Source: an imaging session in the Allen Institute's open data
# Similar excitation, unequal output: one visual cortex neuron and 135 of its inputs

Two moving gratings, 45° apart, drove the observed dendrites of one neuron in mouse visual cortex, the second delivering about four-fifths as much extra glutamate as the first. Over 50 presentations, the first produced 32 calcium events in the cell body. The second produced one, no more than a grey screen would have. Even brief surges of input of the same size had different effects under the two gratings.

The excitation visible here therefore points to what the cell prefers, but does not explain how selective it is. The inputs also have an organisation that their sum conceals. One in nine is quietened by gratings. A few distant pairs each behave like terminals of a single axon. And in spells, the whole set pulses together five or six times a second.

## The cell and the experiment

The neuron lay 184 µm below the surface of primary visual cortex in a three-month-old male mouse. Its depth and shape suggest a layer 2/3 pyramidal cell. Such cells are known to collect thousands of excitatory synapses from layer 4, from their neighbours and from more distant sources, and to fire sparsely.

This one carried two fluorescent sensors. A green one, iGluSnFR4f, reported glutamate arriving at its surface. In other work this sensor detects the release caused by single presynaptic spikes and decays in about 26 ms (Nature Methods, 2025, PMC12904790). A red calcium sensor in the cell body, or soma, reported output. A SLAP2 two-photon microscope followed both in two planes 23 µm apart, giving 200 samples per second.

Of 154 sites of glutamate release, 135 were assigned to seven of the cell's dendrites, 8 to 107 µm from the soma. The other 19 were not assigned to its traced tree and serve as a rough comparison. The sites are a small sample of the cell's synapses, biased towards active ones near the soma. Inhibition is invisible to the glutamate sensor.

For 24 minutes the head-fixed mouse viewed gratings drifting at 2 cycles per second, each shown for 2 s with a 1 s pause. Eight directions and a blank appeared 50 times each. Directions are given as stimulus angles, and signal sizes as percentage changes in fluorescence (ΔF/F). No running or pupil measurements were available.

Glutamate began to rise 30 to 35 ms after a grating appeared and peaked at 135 ms. Single release events lasted about 31 ms at half height. The median site produced 0.25 clear events per second, with a range of 0.04 to 1.2, and the busiest tenth of sites supplied a quarter of all events. The soma produced 119 calcium events in all, about five a minute. Both counts miss small events, and a somatic event may well be a burst of spikes.

## From broad input to narrow output

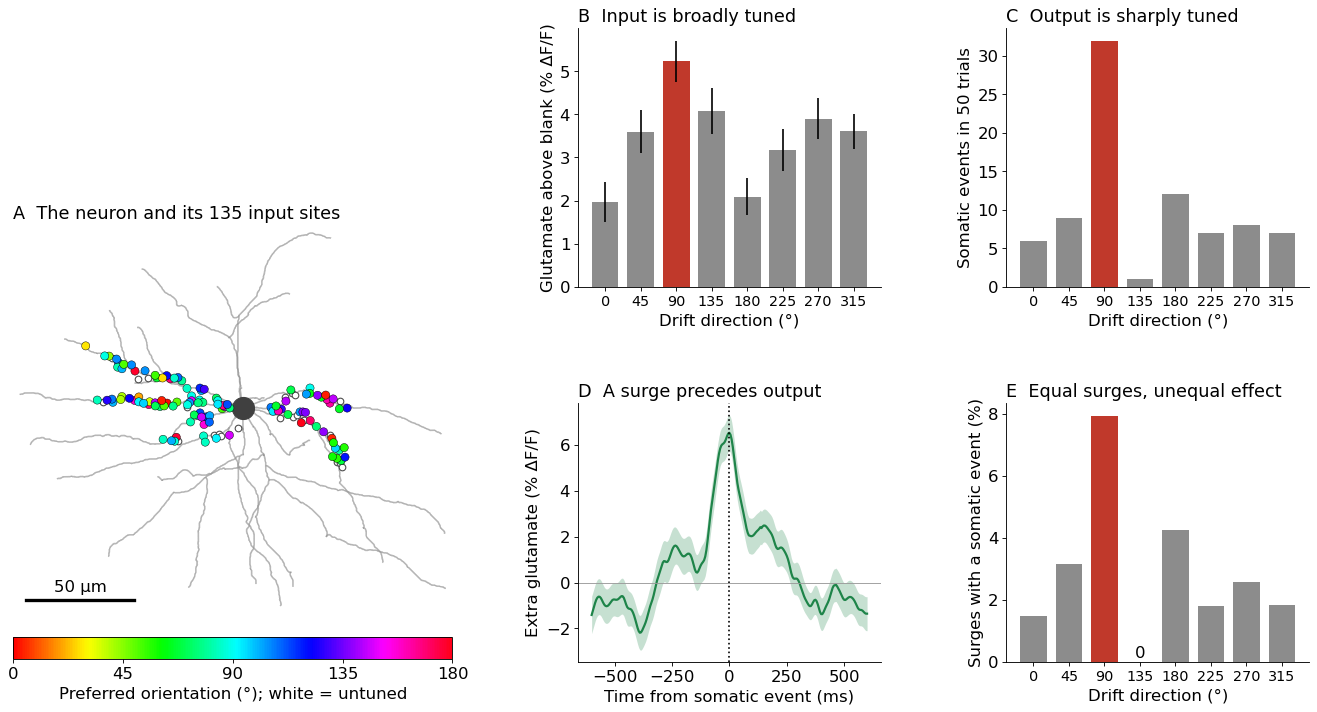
**1. Every sampled dendrite leans towards the soma's preference, but only gently.** Of the 135 sites, 112 distinguished among directions, and their joint pattern identified the direction on 98% of held-out trials. Their sum alone identified it on 18%, against a chance level of 12.5%.

That sum was largest at 90°, where it rose 5.2% above the blank level, and smallest at 0° and 180°, where it rose about 2% (panel B). These values use a running baseline, which trims sustained responses; against a fixed one, 90° gave 8.3%. The soma also preferred 90°, but far more strongly (panel C). This direction drew 19% of the evoked glutamate and 39% of the somatic events during gratings, 32 of 82. The opposite direction drew eight events.

The neighbouring direction, 135°, drew the second-largest input, 4.1%, which was not reliably less than at 90°. Yet it drew a single event, where the grey-screen rate predicts seven or eight. That hints at suppression, but average somatic calcium shows only a failure to respond: 0.4% at both 135° and the blank, against about 3% at 90°.

No dendrite stood apart. The pooled input of each of the seven preferred an orientation between 93° and 100°, or between about 90° and 125° when only large, discrete release events counted. Along a dendrite, preferences were intermingled (panel A): sites 3 to 10 µm apart differed by 42° on average, against 41° for random placement. Only sites within 2 µm were more alike, and at that distance their light mixes. This even distribution fits the report that layer 2/3 neurons largely keep their orientation tuning when individual dendrites are cut off (Nature Communications, 2019, PMC6879601).

It is tempting to conclude that the cell chose partners that share its preference. Of its 112 tuned sites, 53 preferred the 90° axis, where an even spread would give 28. But so did 10 of the 15 tuned sites outside the traced tree. The bias was also weaker, 40 of 108 tuned sites, for discrete events. Some of it probably belongs to the surrounding tissue, including glutamate from nearby synapses. The cell may simply have inherited a local bias.

**2. The soma fires on surges of input, and how well a surge works depends on the stimulus.** Its best grating evoked a clear somatic event on 23 of 50 trials. Calcium still rose by about 2% on the others, probably from firing too weak to count. The clear events were marked by a brief rise of glutamate, starting about 100 ms beforehand and peaking as calcium rose (panel D). Over the last 80 ms, input stood 5.3 ± 0.7% above what the stimulus alone predicted, about two-thirds of the full sustained response to the best grating. In discrete terms, the sampled sites delivered about six release events in that window instead of the expected 3.7.

The surge was widespread. It appeared on all seven dendrites, was positive on average at 127 of the 135 sites, and reached the unassigned sites too. It was as large before events on a grey screen (6.2%) as before events at 90° (6.0%). Spontaneous and evoked firing thus seem to share a trigger, a momentary rise in the activity of the local network.

A surge was far from sufficient. Summed input reached the level typical of the moment before firing 1,727 times, and only 3% of these peaks came with a clear somatic event. The success rate depended on the grating (panel E). It was 17 of 214 at 90°, or 7.9%, against 2.1% for the other directions together (p = 0.001, allowing for the choice of the best direction). At 135° it was none of 190, although those surges were just as large. Nor was a visible surge necessary: a quarter to a third of somatic events followed input that was weaker than usual for that stimulus.

A spike threshold is known to sharpen tuning, and probably does so here. But a fixed threshold on the observed sum would treat equal surges equally. Something else must vary with direction. Inhibition recruited strongly at 135° is one guess. Unseen synapses with sharper tuning, or a few synapses with disproportionate weight, would serve as well. Glutamate release does not reveal how much current a synapse passes.

## What the sum conceals

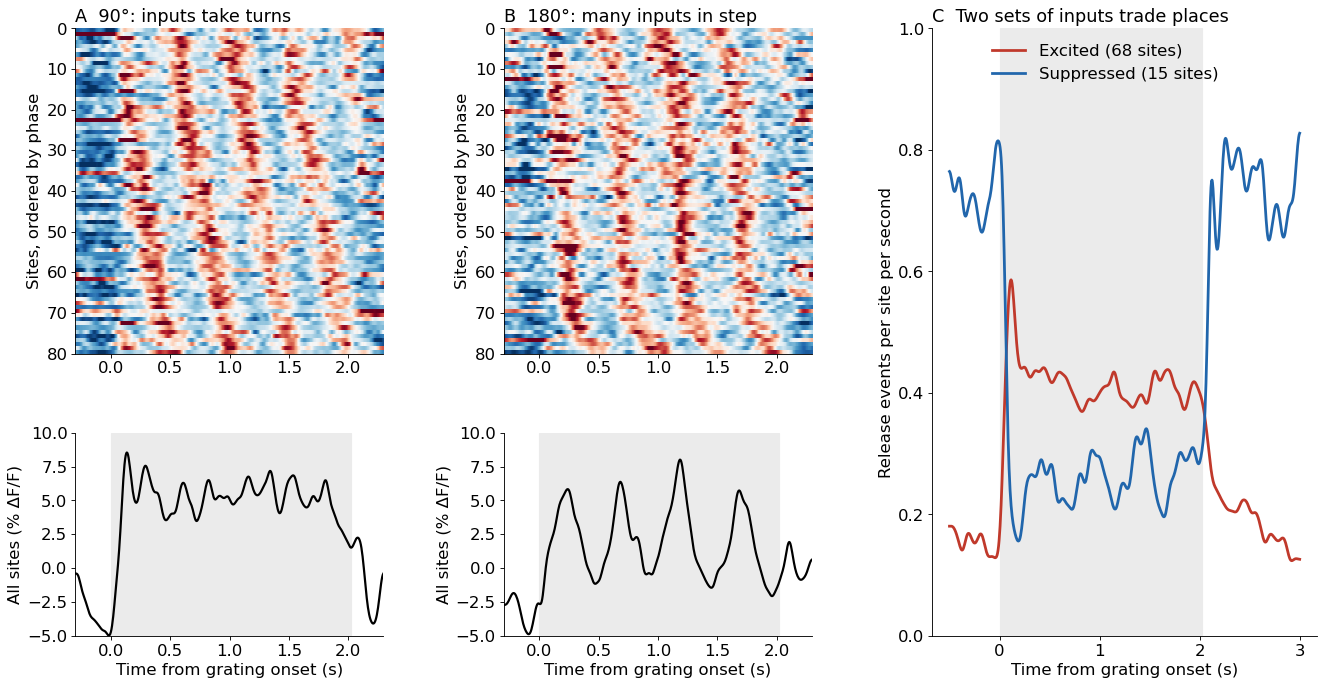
**3. At the preferred direction, rhythmic inputs cancel, yet the soma keeps the beat.** Nearly every site, 134 of 135, pulsed with the 2 Hz cycle of at least one grating, and 100 did so in their discrete release events. This is expected of presynaptic cells that respond when a light or dark bar crosses a particular place. Panels A and B show the 80 most rhythmic sites for the two extreme directions, ordered using separate trials, with red for high glutamate and blue for low.

At 90° the sites took turns, covering the whole cycle. The average site oscillated with an amplitude of 7.7%, but their mean oscillated by only 0.4%, no more than noise. At 180° the sites oscillated slightly less, 6.5%, but many peaked together, leaving 3.5% in the mean. So 54% of the modulation survived summation at 180° and 5% at 90°, not reliably below the 11% that random timing would leave. At 0° only 6% survived, and at the other five directions 20 to 40%. Since 0° and 180° are the same bars moving opposite ways, the layout of receptive fields cannot alone explain the alignment. Perhaps response delays offset differences in position for one direction only.

One might expect a neuron to prefer the stimulus that brings its inputs into step. This cell preferred one that did not. Alignment probably still helped at 180°, which gave the second-highest somatic count, 12 events, from nearly the weakest mean input. These few events fell close to the peaks of the summed input, with a phase concentration of about 0.85 on a scale from 0 to 1.

More surprisingly, the output at 90° was rhythmic although the summed input was not. Somatic events clustered in one part of the cycle, with a concentration of 0.50 (p = 0.0003). An equally weighted sum of these sites does not explain this. Single dendrites kept a rhythm of 1 to 3% at differing phases, so the soma may listen to some more than others. The beat could also come from unseen synapses, or from inhibition closing part of each cycle.

**4. A small set of inputs is busiest at rest and withdraws during gratings.** Averaged over directions, gratings excited 68 sites, raising their rate from 0.15 to 0.41 events per second. At 15 other sites, 11% of the total, release fell from 0.62 to 0.26 events per second (panel C). Each of these was below its blank rate for at least six of the eight directions. Their activity dropped soon after the grating appeared and returned promptly when it vanished.

These sites released more than their number suggests. They included most of the ten busiest sites on a blank screen. They supplied 31% of release events then, but only 9% during gratings. Sites picked on half the trials gave a similar result on the other half, about 26% and 8%. They lay on five dendrites, and no two were close enough to be one synapse counted twice. A mostly separate group of 11 sites, three of them also suppressed, gave a burst peaking about 90 ms after the grating ended.

A grating thus changes who is driving the cell as well as how much. Total release rose by about half, from 0.23 to 0.33 events per site per second. The soma's overall rate changed similarly, from about four events a minute on grey to six during gratings.

Neurons suppressed by contrast have long been known as a small minority in the visual system. In mouse cortex, many are inhibitory VIP cells (eLife, 2020, PMC7591255). The signal here is glutamate, so this cell appears to receive an excitatory version of that message directly. The axons could come from the thalamus, or from cortical cells that are inhibited whenever gratings activate their neighbours.

## Inputs that act together

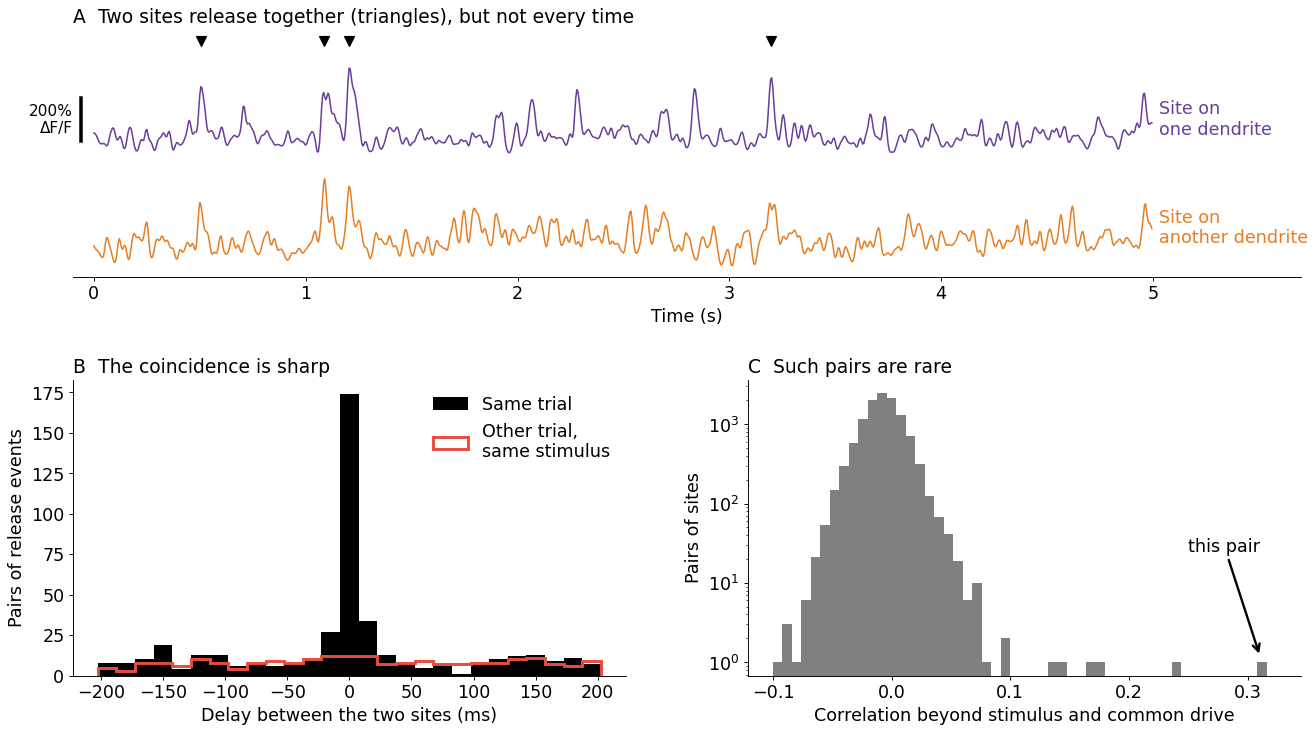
**5. A few pairs of distant sites behave like two terminals of one axon.** Most pairs of sites had almost nothing in common beyond the stimulus and the fluctuations shared by all. Among 11,440 pairs more than 5 µm apart, six stood clear of the rest, with remaining correlations of 0.14 to 0.31 (panel C). In three of them, both sites belonged to the traced cell.

The strongest pair lay on different dendrites, about 20 µm apart through the tissue but 70 µm apart along the tree. The two sites released within 10 ms of each other 215 times, against 20 times when different trials of the same stimulus were compared (panel B). Such coincidences made up 37% of the quieter site's events, and they continued on a grey screen. The sites' average visual responses correlated at 0.78, against 0.13 for a typical pair. A second pair linked the same two dendrites, with 104 coincidences against about 15 expected. The third lay 9 µm apart on one dendrite. Stray light is less firmly excluded for these two.

The strongest pair is unlikely to be one synapse seen in both planes. Neighbouring sites did not share the effect, and either member could fail while the other released strongly. Of the largest quarter of events at each site, 15 to 18% had no detectable counterpart. Panel A shows a stretch rich in coincidences that also contains such lone events.

The simplest explanation is one axon making two contacts, with each spike reaching both and release at each left partly to chance. Connected cortical neurons are known to form several contacts, which makes a connection more dependable than one synapse alone. Two tightly synchronised presynaptic cells remain possible, since the axons were not traced.

**6. Weak shared fluctuations have a similar structure with and without a stimulus.** On a timescale of 100 ms, sites in different planes correlated at 0.057 on a blank screen. During gratings, their fluctuations around the mean response also correlated at 0.057. In both conditions, the strongest common pattern accounted for about 8% of the variance, and it weighted the sites similarly (r = 0.69). Some of it may be diffuse glutamate, since discrete events correlated at only 0.01. So small a correlation still matters, because private noise averages away across many synapses while the shared part accumulates. It is the probable source of the surges that precede firing.

Pairs with similar visual responses were also more closely linked when there was nothing to see. The most similar tenth correlated at 0.074 on the blank screen, and the least similar tenth at about 0.04. About two-thirds of that gap reflected how strongly each site followed the common fluctuation. The small remainder may mean that presynaptic cells with like responses share input or excite one another, as is known for neurons in this layer.

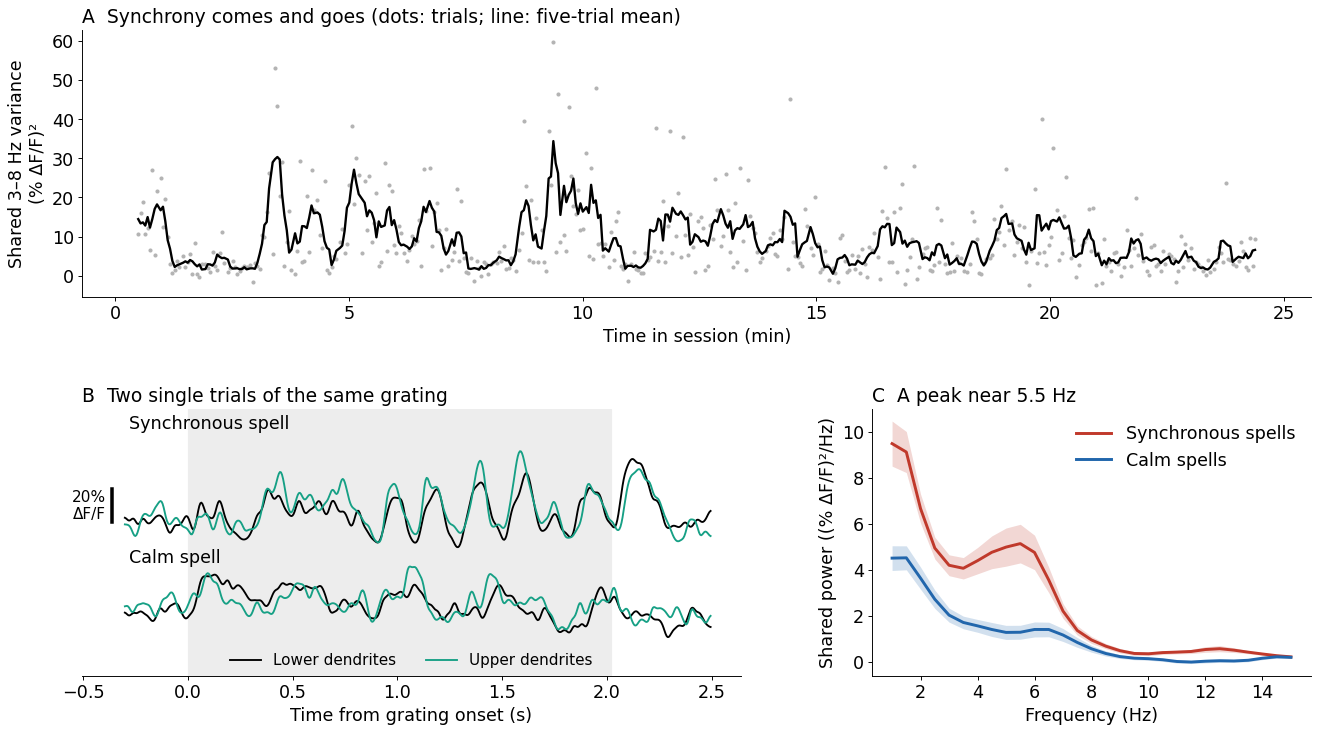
**7. In spells, gratings set off a 5 to 6 Hz rhythm that brings no evident extra firing.** Over tens of seconds to minutes, the input moved between calm and synchronous spells (panel A). In synchronous spells, gratings could set off trains of glutamate pulses that rose and fell together in both planes. Panel B shows a strong example. The rhythm peaked near 5.5 Hz, distinct from the grating's 2 Hz (panel C).

Between the calmest and the most synchronous third of the session, shared variance at 3 to 8 Hz rose 2.8-fold. The correlation between the two planes in that band rose from 0.40 to 0.65. Tissue movement is an unlikely cause. The rhythm appeared in the timing of discrete release events, and the soma's own green fluorescence barely followed it (r = 0.06). It also depended on the stimulus, being two to three times stronger at five directions, including 90° and 135°, than at 0°, 180°, 315° or the blank.

The spells changed the timing of input much more than its amount. The initial response to a grating was nearly halved, from 11% in calm spells to 6% in synchronous ones. But release rates during gratings were 0.33 and 0.34 events per second, and direction could be read from the inputs on 97% and 99% of trials. The soma produced 37 events in calm spells and 38 in synchronous ones. During the gratings themselves it fired, if anything, less when input was synchronous, but so few events cannot exclude a halving or a rise by half.

Bouts of 5 Hz activity are known in the visual cortex of awake mice, both spontaneous and visually evoked (Communications Biology, 2026, PMC12894671), and familiar stimuli induce them strongly (Journal of Neuroscience, 2021, PMC8018737). The spells here plausibly reflect changes in arousal. Images of the soma's plane were lost, probably to movement, three times as often in calm spells, which hints that the rhythm belongs to a still mouse. That remains untested.

## How far this reaches

These results describe one cell in one mouse, and those on its output rest on 119 events. The soma also changed during the session. Its red fluorescence faded by 40%, and 50 of its events fell in the first fifth of the recording. Fading, adaptation and arousal cannot be separated. Its preference survived, however: in the second half, 12 of 27 events during gratings came at 90° and none at 135°.

Within those limits, the cell receives a detailed description of the stimulus on intermingled synapses, with a mild overall bias that matches its own. Network surges seem to supply many of the occasions to fire. Which occasions it takes depends on something the summed glutamate does not show. Recording its membrane voltage during the 90° and 135° gratings would help to tell whether that is inhibition or excitation from elsewhere on the tree.

